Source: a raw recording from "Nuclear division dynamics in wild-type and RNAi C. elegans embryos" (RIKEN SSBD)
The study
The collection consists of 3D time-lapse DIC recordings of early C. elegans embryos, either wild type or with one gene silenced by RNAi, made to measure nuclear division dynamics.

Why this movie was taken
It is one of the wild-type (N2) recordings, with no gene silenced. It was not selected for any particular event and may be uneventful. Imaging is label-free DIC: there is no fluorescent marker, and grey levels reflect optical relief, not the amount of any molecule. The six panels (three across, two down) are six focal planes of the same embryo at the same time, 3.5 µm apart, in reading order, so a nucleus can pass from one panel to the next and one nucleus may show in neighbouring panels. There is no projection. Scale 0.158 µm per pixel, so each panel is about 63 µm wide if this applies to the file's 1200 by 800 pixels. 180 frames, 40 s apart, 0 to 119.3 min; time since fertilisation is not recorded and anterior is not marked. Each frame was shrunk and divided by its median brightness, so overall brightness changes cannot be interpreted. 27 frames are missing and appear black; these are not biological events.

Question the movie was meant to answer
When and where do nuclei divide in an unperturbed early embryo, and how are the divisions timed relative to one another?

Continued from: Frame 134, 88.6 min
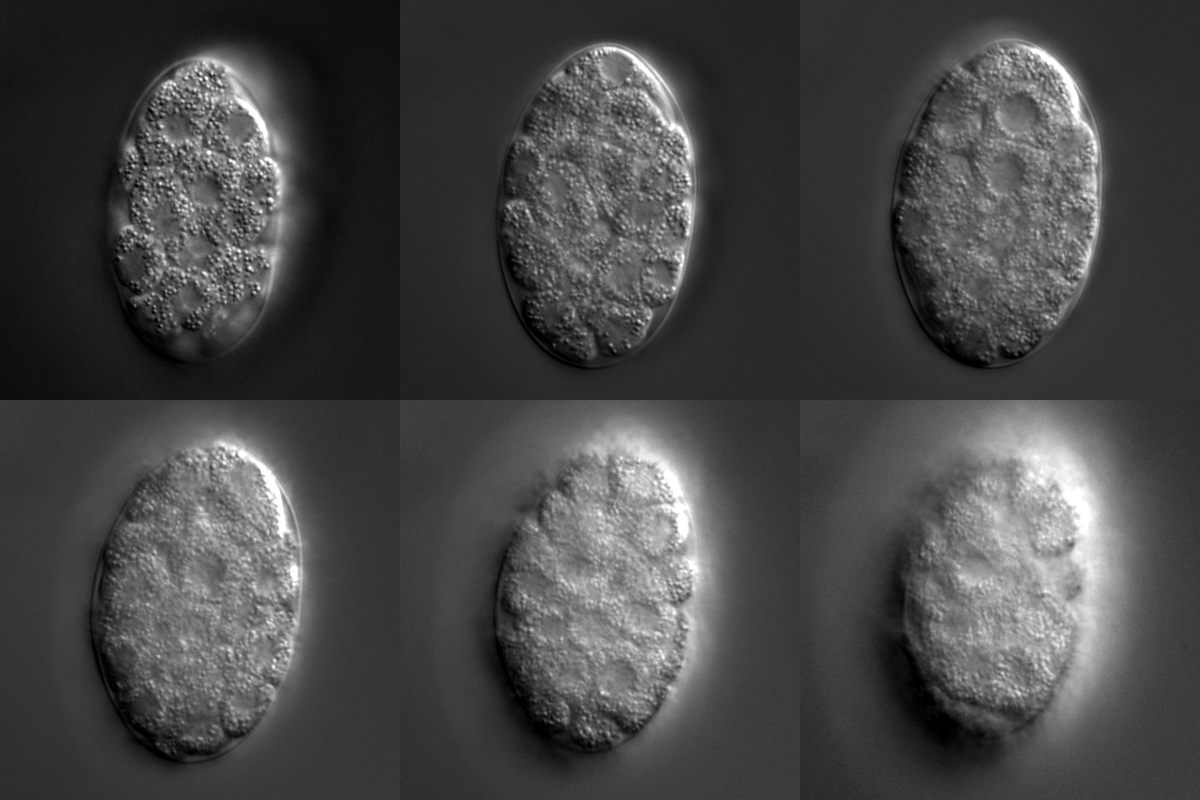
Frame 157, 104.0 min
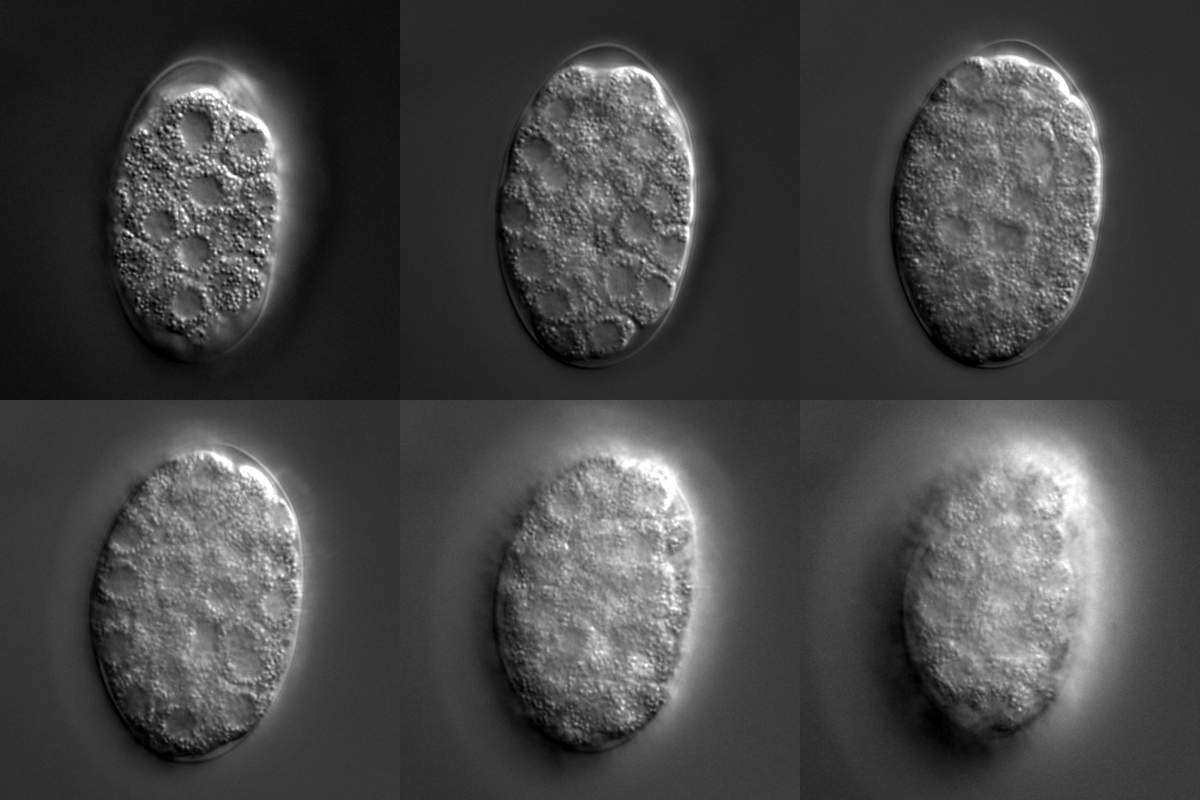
The surface cells, mostly AB descendants, are in another long interphase, while the internal gut precursors beneath them apparently divide. In the shallow plane, the nuclei, small and indistinct at 88.6 min, have enlarged into crisp round areas by 96 min and keep nearly the same relative positions to 104.0 min, with no clear furrow. Continued nuclear import and chromatin decondensation probably drive this growth, and about 15 min without another wave again fits a lengthened AB cycle.

Below, the two large nuclei read as Ea and Ep stay in the interior until they are lost, Ea's by about 94 min and Ep's at about 96 min. By 97–99 min smaller round nuclei appear nearby and remain to 104.0 min. This is probably the two-to-four-cell E division, some 40 min after E divided and more than 20 min after the MS daughters. In other embryos the Ea/Ep cycle lasts about 42 min, and they divide about 19 min after the MS daughters, a delay that depends partly on WEE-1.1 [PMC4152275]. Not every new nucleus can be assigned to a parent.

A gap at the posterior pole opens after 94 min, reaching about 5 µm in the shallow plane. Stronger cell adhesion or continued inward movement could be drawing cells off the shell; neither is resolved.

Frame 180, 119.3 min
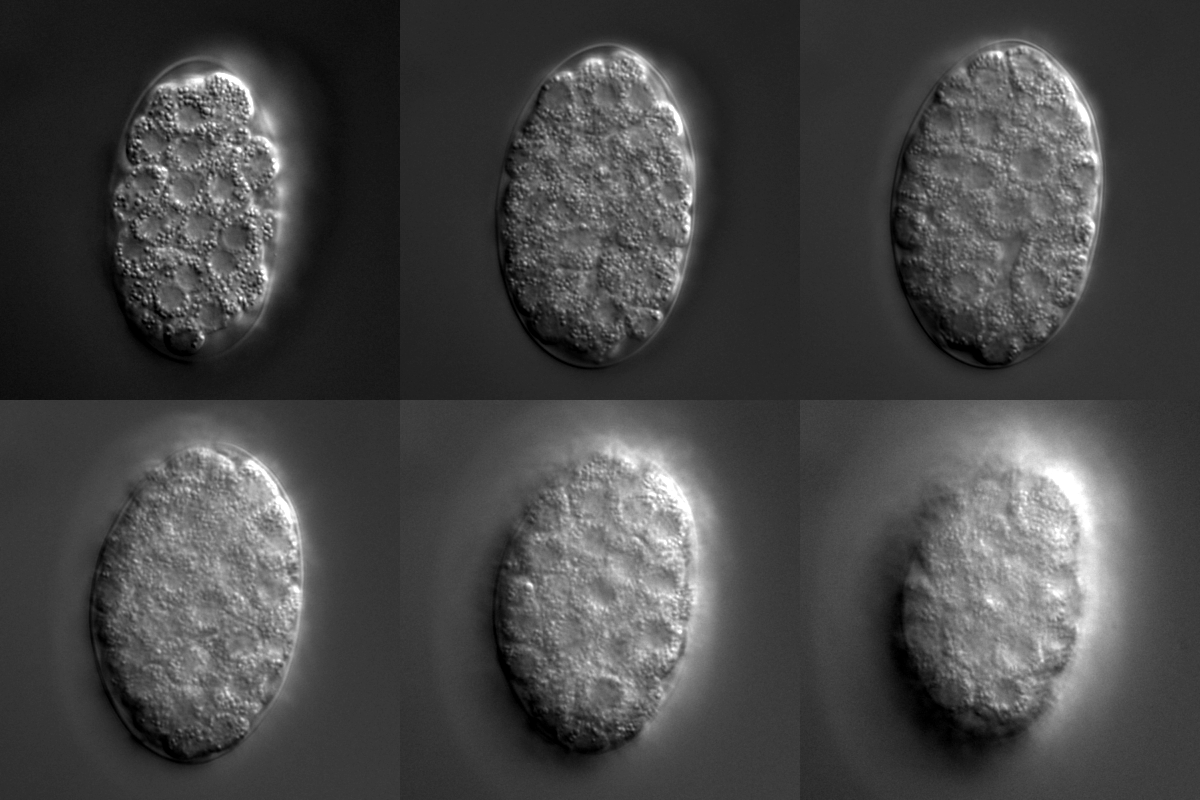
The surface cells, mostly AB descendants, end their interphase and divide again, probably the 32-to-64 AB round. Their nuclei are still large and crisp at 106.6 min. By 112.0 min many are lost or distorted, and a central cell has a long clear zone along the embryo's axis, probably a spindle. Smaller, separate nuclei appear by 114.0 min, and by 119.3 min roughly twice as many fill the shallow plane, regrowing in smaller cells. A cell toward the ventral side of the posterior half still holds a round nucleus at 114.0 min and loses it by 114.6 min, so entry remains staggered.

This round comes about 25 min after the last, roughly double the early interval. In known embryos, smaller nuclei and diluted maternal regulators contribute to such lengthening; neither is measured here.

The dividing cells round up and notch the outline, and the posterior gap narrows as they spread, its ventral part from about 50 to 15 µm² in the shallow plane. A cleft-like boundary now runs lengthwise through the anterior half of a deeper plane, well away from where the E cells went in. It may reflect later internal rearrangement, but no further ingression can be established.

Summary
The embryo turns one polarised cell into lineages with different cell-cycle clocks, while the shell, cell contacts and spindle and cortical forces arrange the daughters. After pronuclear centration, the zygote divides unequally (furrow by 5.3 min). AB begins furrowing at 18.0 min and P1 by 20.7 min, giving a rhomboid four-cell embryo. AB's daughters divide next, skewing in opposite directions at different depths (31.3–33.3 min), followed by EMS (furrow at 36.0 min) and P2 (39.3 min). AB granddaughters divide again around 46.7 min, giving twelve cells by 52.0 min. Later AB rounds centre near 62, 87 and 112 min, with longer interphases in which nuclei regrow. Gastrulation begins during the first long AB interphase: the gut precursors Ea and Ep move inward from the posterior-ventral surface from about 65–75 min, are probably internal by 88.6 min, and probably divide there at 94–97 min. Known work attributes the early differences to PAR-dependent partitioning of cell-cycle regulators, and later lengthening partly to falling cell size and maternal supply; this movie measures no molecules.

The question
The movie answers the question clearly up to eight cells and partly afterwards. P1 lags AB by about 2.7 min (18.0 and 20.7 min). AB's daughters divide together, probably completing by about 33–36 min, then EMS at 36.0 and P2 at 39.3 min. The zygote, P1 and EMS divide roughly along the long axis; P2's spindle zone runs across the posterior end, giving dorsal C and ventral P3; AB starts along the viewing axis, then swings obliquely, and its daughters divide largely in depth. Surface AB rounds lie about 13–16 min apart until about 62 min, then about 24–25 min. MS furrows at 53.3, E divides by 56.0, C near 58, P3 probably near 64, the MS daughters near 73, C's daughters near 81–82 and the E daughters probably near 94–97 min. Crowding, coarse focal spacing and missing frames prevent complete lineage tracing, and division times are furrow or nuclear-loss estimates.

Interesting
1. ABa's and ABp's shallow and deep parts move in opposite anterior–posterior directions (31.3–33.3 min), and ABpl later moves ventrally (38–44.7 min). This could be chiral cortical flow establishing left–right asymmetry. I am fairly confident of the skew, less so of ABpl's active migration. Tracking NMY-2::GFP and a membrane marker, with RhoA pathway perturbation, would test it.

2. AB's spindle apparently swings from the viewing axis to an oblique one within about 80 s (16.7–18.0 min). Chiral flows drive AB skew in other embryos [PMC7394549]; the shell may also steer the elongating spindle. Confidence is moderate, because embryo rolling could contribute. Imaging tubulin and myosin in shell-free and differently compressed embryos would separate these.

3. Ea's nucleus travels from about 8 to 16 µm from the ventral surface between 64.6 and 88.6 min while a neighbouring ventral nucleus stays put, and the E daughters wait about 40 min to divide, as known [PMC4152275]. A posterior-ventral gap widens meanwhile and closes when C's daughters divide (82–84.6 min); a posterior gap opens again after 94 min and narrows in the next AB round. I am fairly confident of ingression; whether it opens the gap is a guess. Volume imaging of membranes and myosin, with cadherin (HMR-1) depletion or loss of WEE-1.1 delay, could test this.

